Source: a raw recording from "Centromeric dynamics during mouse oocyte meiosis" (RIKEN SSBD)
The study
The collection contains time-lapses of mouse oocytes in meiosis, on SUMO, the PIAS ligases, Sgo2 and PP2A at centromeres, and on centromeric cohesion.

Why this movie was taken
It is one of several recordings of oocytes expressing components of the SUMO pathway. The construct is known only from its folder name, UBC9, the SUMO-conjugating enzyme. Green is probably tagged UBC9; magenta is unnamed here and is probably H2B-mCherry, marking chromosomes. No drug or other treatment is stated. It is one of two recordings in the session, probably consecutive parts; which part is not stated. There are 15 frames, about 9.41 min apart, from 0 to 131.7 min; the meiotic stage at time zero is not recorded. Each frame is a maximum projection of 10 planes 2.7 µm apart, so depth is lost and objects at different heights can overlap. The field is 30 µm (0.085 µm per pixel), only part of an oocyte. Images are smoothed, gamma 0.8, with one fixed contrast per channel; a weak channel may show mostly background. Bleaching is uncorrected, and whole-field jumps are probably microscope re-centring. The recording was not selected for what it shows.

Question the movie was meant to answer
Where is tagged UBC9 relative to the chromosomes, and do its distribution and the chromosomes' arrangement change over the recording?

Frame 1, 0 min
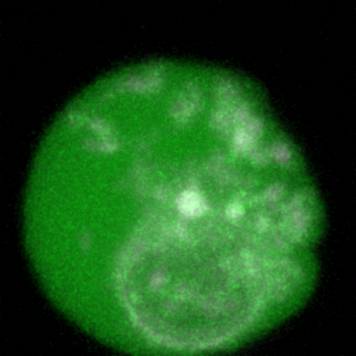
The oocyte is still in prophase I, with its germinal vesicle intact: the tagged protein, probably UBC9, fills a nucleus about 25 µm across and stops sharply at its edge, while the surrounding cytoplasm is almost dark at this contrast. UBC9 is the only known E2 enzyme of the SUMO pathway. It takes SUMO from the E1 enzyme and passes it to target proteins, often with help from E3 ligases such as PIAS proteins. In mouse oocytes generally, high cAMP holds CDK1 inactive during the arrest. When CDK1 activates, the nuclear envelope breaks down, bivalents condense and a spindle assembles around them.

The chromatin, probably reported by H2B, is not yet resolved into separate bivalents. It forms a rim around a nucleolus roughly 12 µm wide, with diffuse patches elsewhere, many near the nuclear periphery. Such a rim suggests the surrounded-nucleolus state typical of fully grown, meiotically competent oocytes. UBC9 is present throughout the nucleoplasm and enriched over some chromatin, most strongly in a compact body beside the nucleolus. That body may be clustered pericentromeric heterochromatin, though no centromere marker confirms it. The nuclear outline is indented on one side, possibly an early sign of breakdown. The recording can test whether UBC9 stays with chromatin if the envelope opens.

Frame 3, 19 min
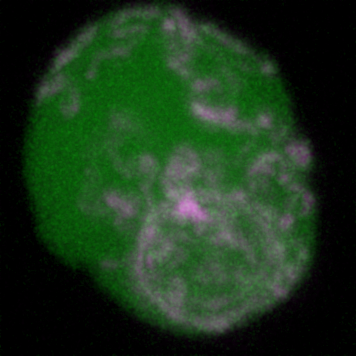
The nucleus appears to be moving toward meiotic resumption: chromatin condenses and the tagged UBC9 leaves it, before the envelope has opened. Little changes by 9 min, when the compact body beside the nucleolus is still rich in UBC9. By 19 min that body's excess over the nucleoplasm has fallen by at least two thirds, although its histone signal stays strong, and nucleoplasmic UBC9 has dropped by about 40%. Such a step, after a steady first interval, fits bleaching poorly, and total histone signal falls by only about a tenth, so a focus shift cannot account for it.

The diffuse chromatin patches have become short, better-defined threads, many against the nuclear periphery, as expected if rising CDK1 activity is driving condensin loading. UBC9 may be losing its binding sites as chromatin is remodelled, while some of the free pool leaks or is exported. The much larger cytoplasm would dilute it, and signal there rises only marginally. UBC9 still stops at the nuclear edge, so the barrier largely holds. The nucleolus and its chromatin rim also persist, while a new indentation suggests the envelope is deforming.

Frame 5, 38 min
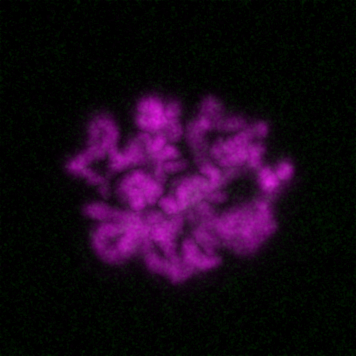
The germinal vesicle breaks down between 19 and 28 min, and the remaining nuclear UBC9 is mostly lost in that single interval. By 28 min the nuclear boundary and the chromatin rim around the nucleolus are gone. A faint UBC9 remnant follows the chromosomes and is brightest in a patch 3–4 µm across that is not the densest chromatin, possibly a nucleolar remnant. By 38 min the chromosome-associated signal has roughly halved. CDK1 generally drives breakdown by phosphorylating lamins and nuclear pore proteins. Most UBC9 was probably held in by the envelope, with only a small pool bound or trapped in chromatin. In a typical 75 µm oocyte, spreading would dilute it about 27-fold. The cytoplasm does brighten slightly at breakdown, as release predicts, though it is too close to the display floor to show whether all the protein is accounted for, so some degradation is possible.

Freed from the periphery, the chromosomes have gathered into a mass about 20 µm across. By 38 min they are thicker, smoother and better separated, some forming loops likely to be bivalents, consistent with continuing condensation. Early microtubules or actin may help gather them, but neither is labelled.

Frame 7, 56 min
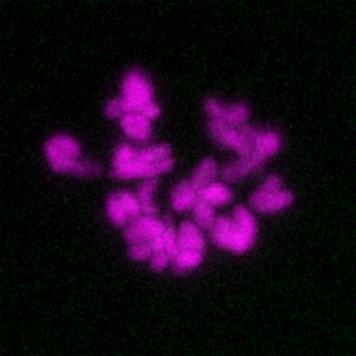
The chromosomes complete much of their individualisation: the tangled mass resolves into thick, smooth-edged bodies with clear cytoplasm between them, probably bivalents singly or in small clusters. Much of this happens by 47 min and continues to 56 min. Rising histone signal fits condensins packing chromatin into a smaller volume, although overlap in depth also contributes. The loop seen at one edge at 38 min opens into a separate curved body, so it was at least partly neighbouring chromosomes crossing in projection.

The set does not contract as it compacts. Its long dimension stays near 20 µm to 47 min and reaches about 22 µm by 56 min, as some peripheral chromosomes move outward and leave an open arc. In other mouse oocytes, microtubules first assemble into an apolar sphere and chromosomes move along its surface toward a prometaphase belt [PMC12457643]. That may be starting here, but shrinkage of each chromosome would also open gaps. No aligned plate is visible.

A weak UBC9 signal still follows the chromosomes, but it falls to under half its 38 min level while histone signal rises, so bleed-through cannot explain it. A small, slowly released chromatin-bound pool is likely.

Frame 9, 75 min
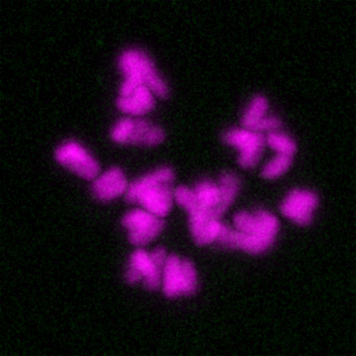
The chromosome set now expands as well as resolving. Its narrower dimension grows from about 17 to 19 and then 21 µm, while the wider one gains only about 1 µm. The crowded cluster along one edge loosens by 66 min, and by 75 min clear cytoplasm separates its outer pair from its neighbours. Condensation alone would open gaps without enlarging the whole set, so this favours outward forces on chromosomes, probably from a growing microtubule ball with chromokinesins acting on the arms. Rotation or flattening of the set could also widen its projection.

Several bivalents turn as they move: one peripheral body with a tail becomes a short rod, while the isolated one opposite becomes compact. Such reorientation fits early, unstable microtubule contacts. Other chromosomes remain central in projection, perhaps above or below a ball, and neither a belt nor a plate is evident. The weak UBC9 signal on the chromosomes keeps fading, to about half its 56 min level, while the cytoplasmic level slowly rises. This fits continued release or exchange rather than re-recruitment, and no centromere-like spots appear.

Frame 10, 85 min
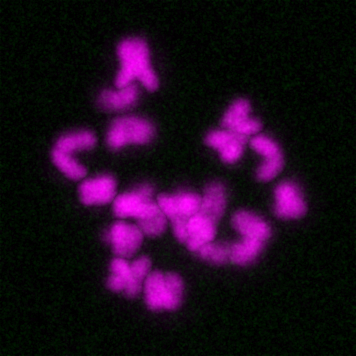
The bivalents keep spreading and turning, but the set now lengthens mainly in one direction: it grows from about 21 to 23 µm along one axis, while the perpendicular width stays near 22 µm or shrinks slightly. Outward pushing by a microtubule ball remains plausible, but this unevenness makes tilting of the whole set a stronger alternative to uniform growth.

Individual chromosomes reorient more clearly. The outermost rod becomes an open C, probably because a curved bivalent has rotated from edge-on, though its arms could also have bent. At one extremity, a crowded cluster resolves into a forked body and a smaller neighbour. Elsewhere, bodies overlapping centrally have rearranged but not separated. Such independent turning fits changing microtubule contacts before stable biorientation, probably with chromokinesins acting on arms.

The bivalents still surround an open space incompletely, without a clear belt or plate. The residual UBC9 on them fades further toward the detection limit and shows no return during this reorientation.

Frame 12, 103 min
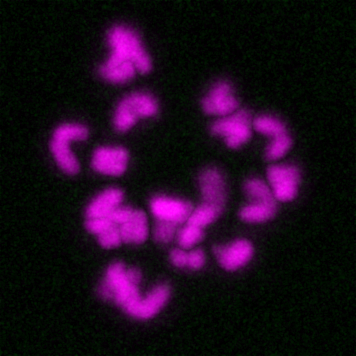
The bivalents continue to separate and turn, and their overall spread slows. The set lengthens from about 23.5 to 25 µm by 94 min, then barely grows by 103 min, while its width stays near 21 µm. Local rearrangement now dominates. The curved chain beside the central group resolves by 94 min into a V-shaped body, a compact body and a small two-lobed one, so that curve was at least partly projection overlap. By 103 min the central row splits, clearing a gap beside the tight cluster. Motion is not simply outward: the block-like bivalent near the C shifts inward, and the forked body overlaps its neighbour again.

Roughly 20 bodies can now be distinguished, close to the 20 bivalents of a mouse oocyte, so few are probably hidden. Their loose ring around a clear area may be an early prometaphase belt seen obliquely, probably bordering unlabelled microtubules, but several bivalents still lie inside it. Mixed inward and outward motion suggests competing kinetochore and arm forces. UBC9 no longer follows the chromosomes clearly. Instead a faint diffuse signal fills the spaces between them, slightly above the outer cytoplasm, perhaps because the spindle region excludes organelles or weakly retains UBC9.

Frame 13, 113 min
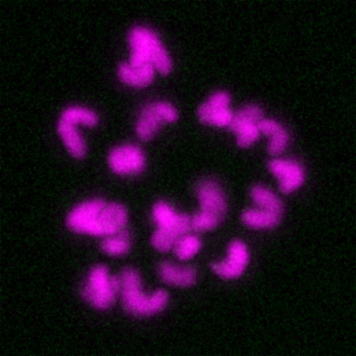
The chromosome set stops spreading but keeps rearranging: it stays about 25 by 21 µm, while neighbouring bivalents move together and others separate. An arched bivalent beside the forked pair and the block-like one both shift inward by over 1 µm, while the C moves toward the forked pair, which itself shifts the same way as the arch. The gap between the arch and the chain opposite narrows from roughly 3.5 to 1.5 µm, so the ring around the clear area is more nearly closed. An early prometaphase belt seen obliquely would look like this, but so would chromosomes spread over the surface of an unlabelled microtubule ball, and several bivalents lie off the ring.

On the far side, the tight cluster moves the other way and sheds a smaller lobe, and the thick J divides into two bodies. These opposed movements cannot be re-centring alone. Turning of the whole set by about 5° in projection explains only a small part, so differential microtubule forces or movement in depth are likelier. One compact bivalent also turns into a bent shape, so orientation is still unstable. UBC9 shows no pattern following the chromosomes, only the diffuse signal between them.

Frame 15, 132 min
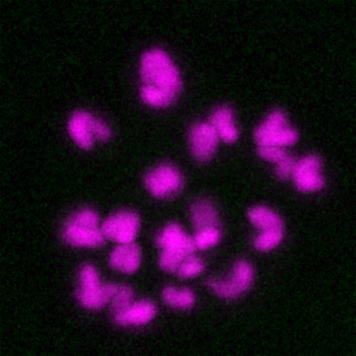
The bivalents go on rearranging rather than congressing, and the sideways sliding seen earlier continues. Apart from a shift shared by the whole set, the arched bivalent moves about 3.4 µm and the block-like one about 2.4 µm the same way, while those on the far side either barely move or go up to 2 µm the opposite way. The arch reaches its neighbour by 122 min, but the chain breaks just beyond it and the block now lies inside the clear area. A three-dimensional shell around unlabelled microtubules, swivelling or shearing, fits this at least as well as a belt.

The set becomes rounder, about 24 by 22 µm. The C shortens from about 5 to 4 µm but stays bent, and the forked pair closes its fork without shortening, both probably by turning. The tight cluster opens into three.

Over 100 min after breakdown, with no plate, the oocyte is probably still in prometaphase I. A stable bipolar spindle in mouse oocytes forms about 3.4 h after breakdown [PMC7253481]. UBC9 shows no enrichment following the chromosomes, though a small centromeric pool cannot be excluded. Its diffuse signal remains slightly higher among them than outside, and the cytoplasmic level has risen slowly since breakdown, the opposite of bleaching; continued synthesis of the construct is a likely cause.

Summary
The germinal vesicle initially holds the tagged protein, probably UBC9, in the nucleoplasm, with enrichment over some chromatin and most strongly in a compact body beside the nucleolus. By 19 min most of that enrichment and about 40% of nucleoplasmic signal are lost while chromatin condenses within a still-bounded nucleus. Between 19 and 28 min the envelope breaks down, probably driven by CDK1. Most remaining UBC9 leaves and the cytoplasm brightens slightly, consistent with release and dilution. A weak chromosome-associated trace then fades gradually over about an hour.

Chromosomes gather into a mass about 20 µm across, then resolve into probable bivalents by 56 min as condensation continues. From 56 to 94 min the set spreads from about 22 to 25 µm while bivalents turn, probably under unlabelled microtubule and motor forces. About 20 bodies are distinguishable by 103 min. From 113 to 132 min, spreading stops but neighbours slide a few micrometres relative to one another. No plate forms, so the oocyte is probably still in prometaphase I. That is expected: a stable bipolar spindle takes about 3.4 h after breakdown in mouse oocytes [PMC7253481].

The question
The movie answers partly. Both changes are clear: UBC9 goes from nuclear and chromatin-enriched (0–9 min), through partial loss (19 min), to a weak chromosome-associated trace that fades from 28 to about 85 min. Late in the recording only a diffuse signal remains, slightly higher among the bivalents than outside them. The chromosomes go from a nucleolar rim and diffuse patches (0 min) to a gathered mass (38 min), then separate, reorienting bivalents (75–132 min).

It cannot give a full account of UBC9 after breakdown. Cytoplasmic signal is near the display floor, so degradation is not excluded; its slow rise to 132 min argues against bleaching dominating and may be new synthesis. A small centromeric pool could be missed. The construct and histone marker are inferred, no centromere or spindle is labelled, and projection hides depth. This is one oocyte, although two others from the same session show the same loss before breakdown and the same fading trace.

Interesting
1. UBC9 leaves the compact chromatin body before the envelope visibly opens. Chromatin remodelling may remove its binding sites or SUMO targets. Fairly sure of the loss, since histone signal is nearly kept and two other UBC9 oocytes also lose nuclear signal in the last frame before breakdown; the cause is not known. Test with single-plane imaging, a centromere marker, FRAP, and CDK1 inhibition.

2. A little UBC9 outlasts the nucleus on condensing chromosomes, fades, and is not visibly regained. It may be a slowly exchanging chromatin-bound pool. Centromeric SUMOylation, if active later, may need only transient or sparse E2, with PIAS ligases supplying location. The fading is fairly sure; the mechanism is speculative. Test by imaging UBC9, SUMO and PIAS together at higher sensitivity, with endogenous tagging and a catalytic mutant.

3. Two neighbouring bivalents slide about 2.4–3.4 µm between 113 and 132 min, while those opposite barely move or go up to 2 µm the other way. A rotating or shearing microtubule ball could cause this. The relative movement is fairly sure; its cause is not, because tilt in projection could mimic it. Test with three-dimensional kinetochore tracking and labelled microtubules, then low-dose nocodazole or chromokinesin depletion.

